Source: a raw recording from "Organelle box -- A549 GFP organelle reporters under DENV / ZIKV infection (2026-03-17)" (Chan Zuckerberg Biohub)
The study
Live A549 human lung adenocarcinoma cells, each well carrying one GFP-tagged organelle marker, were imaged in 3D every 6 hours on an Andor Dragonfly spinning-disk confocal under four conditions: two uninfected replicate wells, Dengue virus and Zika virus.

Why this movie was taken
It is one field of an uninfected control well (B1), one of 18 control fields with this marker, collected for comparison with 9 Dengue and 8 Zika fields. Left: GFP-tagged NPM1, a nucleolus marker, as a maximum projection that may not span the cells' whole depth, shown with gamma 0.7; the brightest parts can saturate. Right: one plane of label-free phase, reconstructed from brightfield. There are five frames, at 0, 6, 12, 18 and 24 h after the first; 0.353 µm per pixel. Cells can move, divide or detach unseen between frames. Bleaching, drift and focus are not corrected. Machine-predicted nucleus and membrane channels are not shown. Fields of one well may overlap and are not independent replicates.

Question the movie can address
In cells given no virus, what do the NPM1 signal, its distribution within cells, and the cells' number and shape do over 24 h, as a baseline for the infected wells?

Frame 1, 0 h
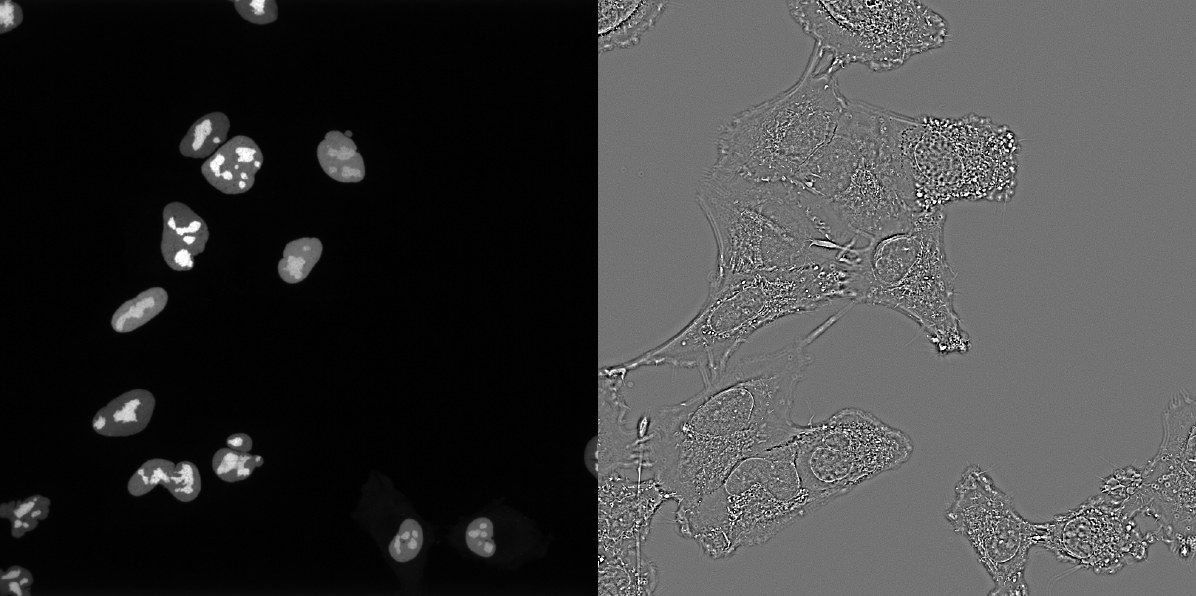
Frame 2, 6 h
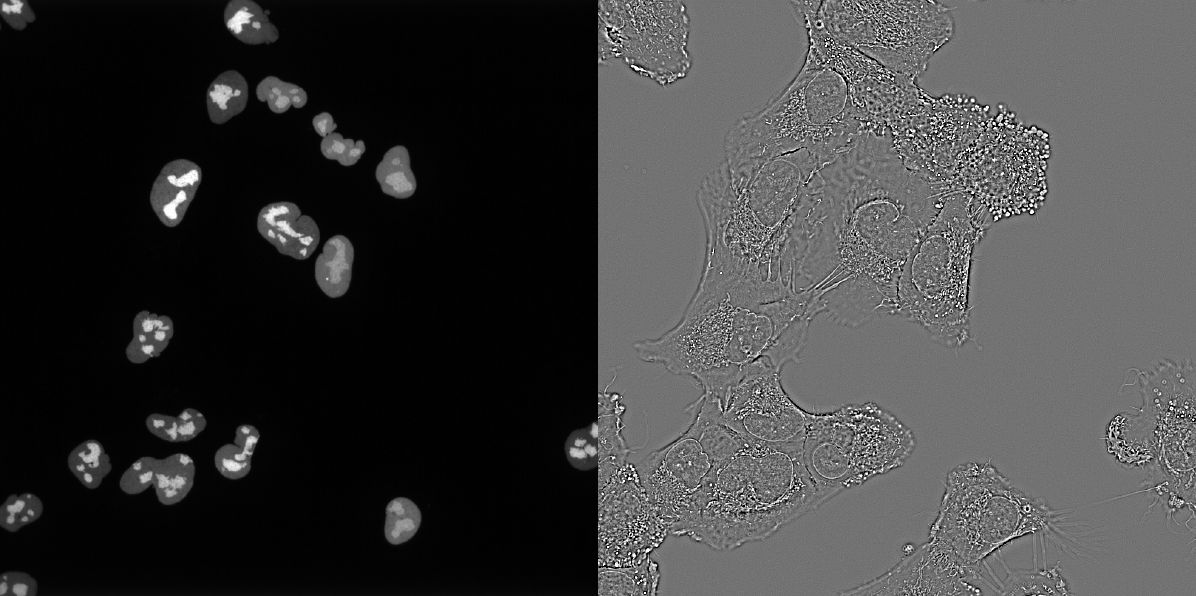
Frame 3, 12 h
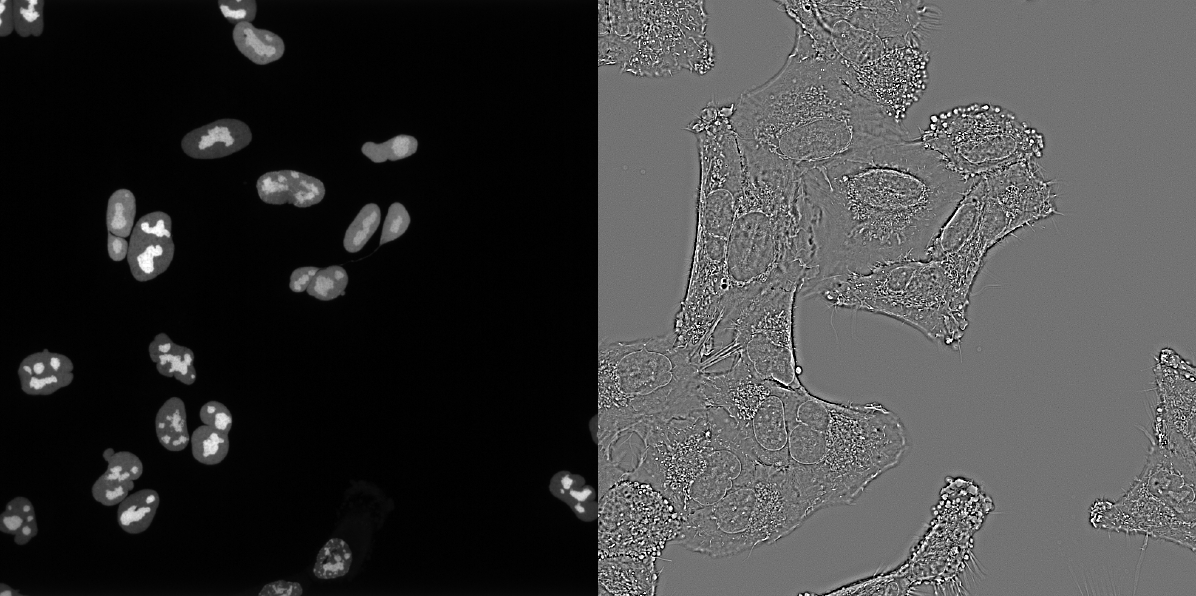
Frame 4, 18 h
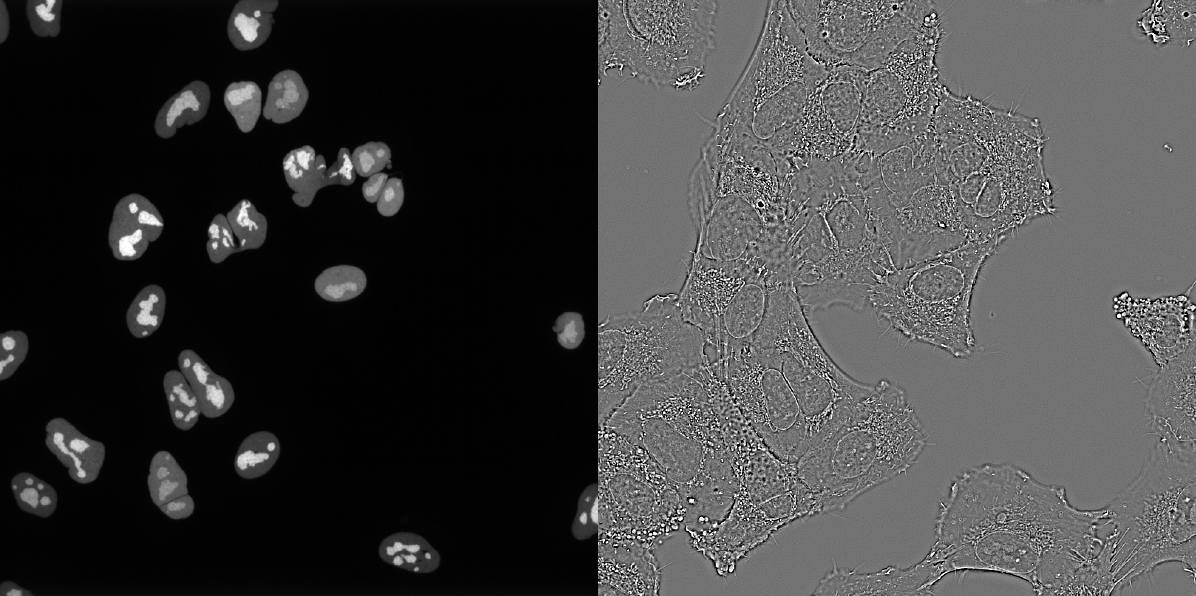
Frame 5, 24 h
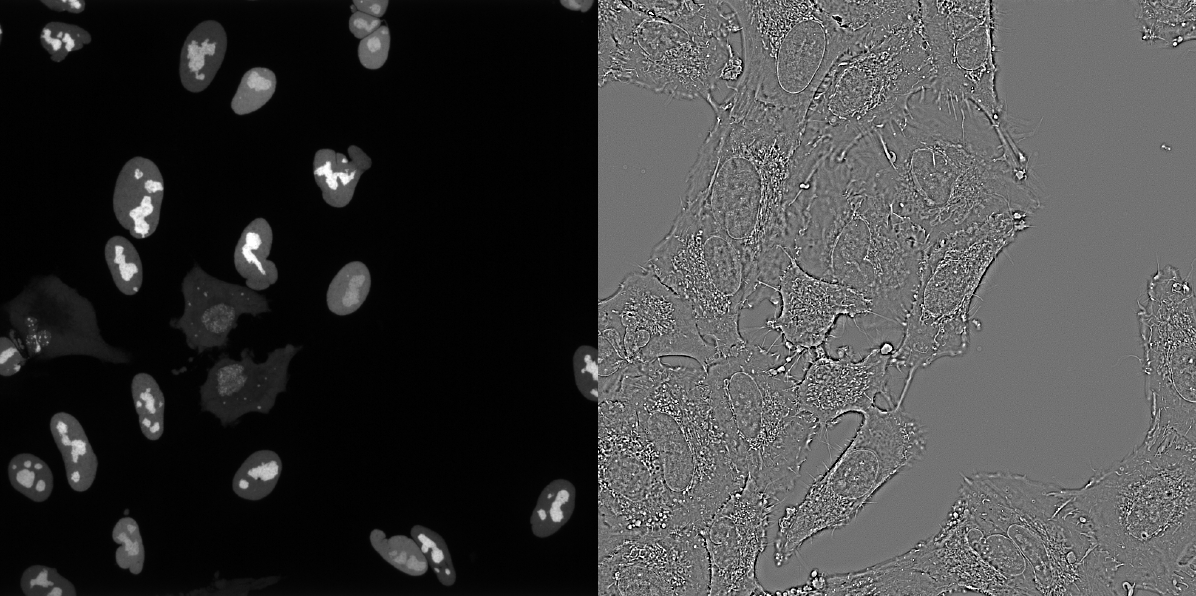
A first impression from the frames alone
Two lasting NPM1 partitioning states, with the weak state clustered among neighbours. Seen: in every frame, nuclei with very bright nucleoli on a dim nucleoplasm sit beside nuclei with pale, smooth nucleoli on a brighter nucleoplasm. The weak kind recurs among neighbours in the upper group, while most of the lower cluster keeps intermediate to strong contrast. Established: NPM1 enrichment depends on rRNA supply, oligomerisation and phosphorylation. Inference: local clustering favours an inherited state, such as tag dosage or ratio of tagged to untagged NPM1, or altered ribosome production, over moment-to-moment noise. If it is a subclone, its share of each well could mimic or hide a viral effect on NPM1.

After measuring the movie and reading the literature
Two distinct NPM1 patterns in one cell line
In six movies of GFP-NPM1 lung cancer cells, four of them without virus, 154 of 584 nucleus detections held the tagged protein only about twofold concentrated in the nucleoli while the rest held it about four- to fivefold, with few in between (14 of 584); one apparent cell family suggests, but does not prove, that the weak pattern passes to daughter cells.

The tests that would settle cause and inheritance (genotype, staining of untagged NPM1, raw volumes, continuous lineages) could not be run here.

NPM1 normally concentrates in the nucleolus. The first reader saw two kinds of nuclei in this uninfected field, and the pixels bear that out. With display gamma undone, the nucleolus-to-nucleoplasm ratio has groups near 1.9 and 4.5. Both occur in 6 of 6 movies: 154 of 584 detections are weak and only 14 of 584 lie at 2.3-3.0. The gap is less clean in the two infected fields. Weak nuclei have dimmer nucleoli and brighter nucleoplasm, so the protein is distributed differently and is not simply scarcer. Saturation would only compress strong ratios. A projection missing the nucleolus would not brighten the nucleoplasm, and edge sharpness is equal; raw volumes were not checked.

Are the classes lasting? Strict 6 h links kept class in 43 of 45 cases, weak in 10 of 11. Looser links kept strong in 114 of 119 but weak in only 29 of 44. The changes I viewed were mostly wrong links, mitoses or segmentation errors; none was a clear switch, and a few stay open. Evidence for inheritance is one apparent family: an isolated weak nucleus, then a weak pair at the same place, still weak 12 h later, with four weak nuclei nearby at 24 h. A GFP thread between weak nuclei in the main movie is suggestive.

Clustering is partly right. Weak nuclei fill the upper right of this field (18 of 22 detections). In pooled controls, like sits with like clearly only at touching or near-touching range. Sisters would do this, and lobed nuclei add to it.

My best inference is a mixed reporter line with two stable forms of the tagged NPM1 or its locus (about 55%). Simple dosage fits poorly because the compartments move in opposite directions. Nucleoli remain visible in phase in weak nuclei, with contrast down 25% against a 78% fall in GFP excess. Smaller nuclei, smoother nucleoli and that lower contrast leave room for a real nucleolar state (about 25%). Virus cannot be the origin, because 107 of 376 uninfected detections are weak.

No paper accompanies the record, which does not say how the line was made. The nearest paper I opened shows that fluorescent NPM1 mutants localise by form and by ratio to endogenous NPM1 (PMC5383266); mixed tagged populations are also known (PMC11037917). What is left is two discrete classes standing side by side in one line. In practice, infected and control NPM1 should be compared within class.

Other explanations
1. Lasting state of the nucleolus in part of the population (altered rRNA production, NPM1 phosphorylation or oxidation, chronic stress), about 25%. For: such triggers move NPM1 to the nucleoplasm (PMC5133708, PMC13663732); weak nuclei are smaller with lower phase contrast, phase texture and nucleolar GFP texture. Against: few intermediates (14 of 584); nucleolus and nucleoplasm levels rise together in the weak class (rho 0.89; 0.49 in strong); one weak cell appears to divide. Nucleolar area fraction is near equal (0.319 vs 0.305, p=0.001).
2. Tag dosage alone, with a normal fusion, about 8%. Against: dosage should move both compartments the same way. Not tested by genotype.
3. Cell-cycle stage or recent division, about 8%. For: newborn-looking pairs can be low (main 0 h 2.0 and 2.1; other4 12 h 2.0 and 2.4); weak nuclei are smaller; some loose weak links become strong. Against: perinuclear haze exceeded the set cut in only 5 nuclei, though that measure missed pairs seen by eye; strict weak links kept class in 10 of 11.
4. Display, focus, saturation or projection, about 4%. A maximum projection that missed the nucleolar plane would dim nucleoli, but should not brighten the nucleoplasm as well; rim sharpness is equal. Not checked in raw volumes.
5. Virus: cannot be the origin, as 107 of 376 detections in the four uninfected fields are weak. A viral shift in the share is untested with one field per virus.

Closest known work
Nearest: PMC5383266 (opened, passages). Transfected fluorescent NPM1 C-terminal mutants; much of mutant E stays nucleolar, and localisation follows the exogenous/endogenous NPM ratio. Same: the form of NPM1 and its ratio to other NPM1 set where it goes. Left as new here: two discrete, side-by-side partition classes in a standing reporter line, without transfection or drug.
PMC5133708 (opened, passages): stress moves NPM1 to the nucleoplasm through Cys275; cites W288/W290 alanine changes as nucleoplasmic. Differs: induced response.
PMC13663732 (opened, passages): Tyr17/Tyr67 phosphorylation destabilises the pentamer and impairs nucleolar integration. Differs: DNA damage and phosphomimetics.
PMC11037917 (opened, passages): describes the HEK293 split-tag library as FACS-enriched mixed populations and edited pools as WT, indel and tagged alleles. Same: mixed tagged lines are a known kind of problem. Differs: no NPM1 two-class finding in the passages read.
PMC4786410, PMC5827731, PMC6265330 (not opened; abstracts): NPM1 joins nucleoli by multivalent interactions.
None of the titles and openings returned by ten searches reported two discrete NPM1 classes in one line; this covers open PMC only.

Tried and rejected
Loose 6 h linking gave 20 apparent class changes of 163, 15 of them weak to strong. Inspection showed mostly identity errors, mitoses or merged nuclei, so I do not read the asymmetry as switching; a few cannot be excluded.
Clustering well beyond touching range: suggestive in this field, not found at 45-200 px in pooled controls, though pairs 200-350 px apart were less alike than chance.
Finding newborn pairs by a perinuclear ring: only five nuclei passed and pairs visible by eye were missed, so no rate of sister agreement was measured.
Viral change in weak share: 25/120 and 22/88 against 107/376 in controls; one field per virus, so not tested as an effect.
The rotated GFP-phase control is slightly positive in weak nuclei (68% above zero), so part of their 0.21 correlation is not nucleolar.
One script stopped on a formatting error at the phase step; that step was rerun in a check.

